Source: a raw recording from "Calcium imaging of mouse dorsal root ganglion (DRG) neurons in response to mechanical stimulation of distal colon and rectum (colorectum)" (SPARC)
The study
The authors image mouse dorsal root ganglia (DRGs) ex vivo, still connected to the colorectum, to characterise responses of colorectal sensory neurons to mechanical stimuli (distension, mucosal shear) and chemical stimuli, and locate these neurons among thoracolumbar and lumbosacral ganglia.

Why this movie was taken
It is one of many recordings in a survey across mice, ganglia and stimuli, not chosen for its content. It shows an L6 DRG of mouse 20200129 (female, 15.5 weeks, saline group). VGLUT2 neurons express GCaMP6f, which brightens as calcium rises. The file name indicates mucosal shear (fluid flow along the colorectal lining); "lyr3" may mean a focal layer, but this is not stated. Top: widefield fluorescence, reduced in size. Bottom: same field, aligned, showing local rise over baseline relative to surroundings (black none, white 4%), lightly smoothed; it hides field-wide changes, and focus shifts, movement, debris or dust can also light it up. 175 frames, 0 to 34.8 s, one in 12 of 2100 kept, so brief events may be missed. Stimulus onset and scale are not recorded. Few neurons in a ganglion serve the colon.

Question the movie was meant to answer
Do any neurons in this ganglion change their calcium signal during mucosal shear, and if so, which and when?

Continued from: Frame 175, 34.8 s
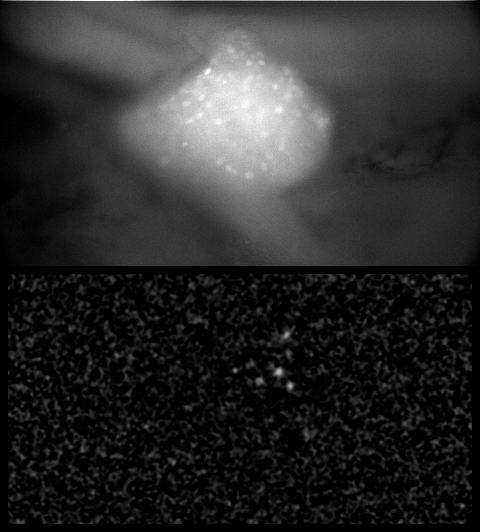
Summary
This L6 ganglion holds somata of VGLUT2 sensory neurons, under 10% of which supply the colorectum [PMC6513768]. Shear should open mechanosensitive channels at their endings; spikes invading a soma would then admit calcium and brighten GCaMP6f. The ganglion showed small, local rises of a few percent without a common onset.

Three small cells give the best evidence of spikes. An outer opposite-flank neuron brightened 15 times between 2.0 and 26.8 s, a deeper interior neuron about as often, and a cell beside the interior disc most strongly at 31.2 and 33.4 s. Their signals rise by about 2 to 3% within 0.2 to 0.4 s and decay in one to two seconds, as single spikes do in these somata [PMC6513768].

Slower signals are harder to read. One resting-bright soma was raised from about 0.6 to 7.8 s with a dip, from 15.6 to about 20.6 s, and from 33.6 s. The flank soma nearer the tip was raised around 0 to 2.6, 3.8 to 5, 8.6 to 9.8, 21.8 to 24.6 and 28.8 to 34.8 s. A marginal site lasted from about 19 to 28 s, and the inner cell longest, from 18.8 s to the end. The ganglion jumped at 1.7, 7.6 and 29.5 s; smears, rings and losses near the jumps show that motion contributed.

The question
The movie answers partly. Some neurons do change their calcium signal, most convincingly the three spiking cells, but none is shown to respond to shear. Stimulus onset is unrecorded. Three shear recordings of this ganglion, including this one, share a pair of opposite jumps about 22 s apart, which two distension recordings lack, so flow probably ran from about 7.6 to 29.5 s here. The outer opposite-flank neuron fired before that start and at about the same rate afterwards (roughly one signal every 2 s), the deeper interior neuron also began before it, and the resting-bright soma lost its signal at the start. The marginal and inner sites rose more than ten seconds after it. One frame in 12 was kept and field-wide changes are hidden, so weak or brief responses cannot be excluded. The frames at 7.8, 21.6 and 31.4 s show the spike-like cells best.

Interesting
1. The deeper interior neuron flashes at the same place in another shear recording and in a distension recording, and the outer opposite-flank neuron does so in a third shear recording, before its likely flow onset too. They probably fire without the stimulus. Confidence in firing is fairly high; its origin is unknown. A longer unstimulated recording, then lidocaine on the nerve, which silenced spontaneous firing in an inflamed-paw model [PMC11017743], would show whether spikes arrive from the periphery.

2. The inner cell's raised level lasts 16 s but climbs slowly, shows no separate steps and lies over haze. A similar slow climb occurs at this site in a distension recording. Fast sustained firing is possible; slow depth drift is at least as likely. A calcium-insensitive red reference would separate them.

3. The cell beside the interior disc fires strongly at 31.2 and 33.4 s, after flow probably stopped, with only weaker brief rises earlier. It could be responding to flow ending or be firing by chance. Confidence in firing is moderate to high, in any link to flow low. Repeated, timed shear with retrograde colorectal tracing would test this.

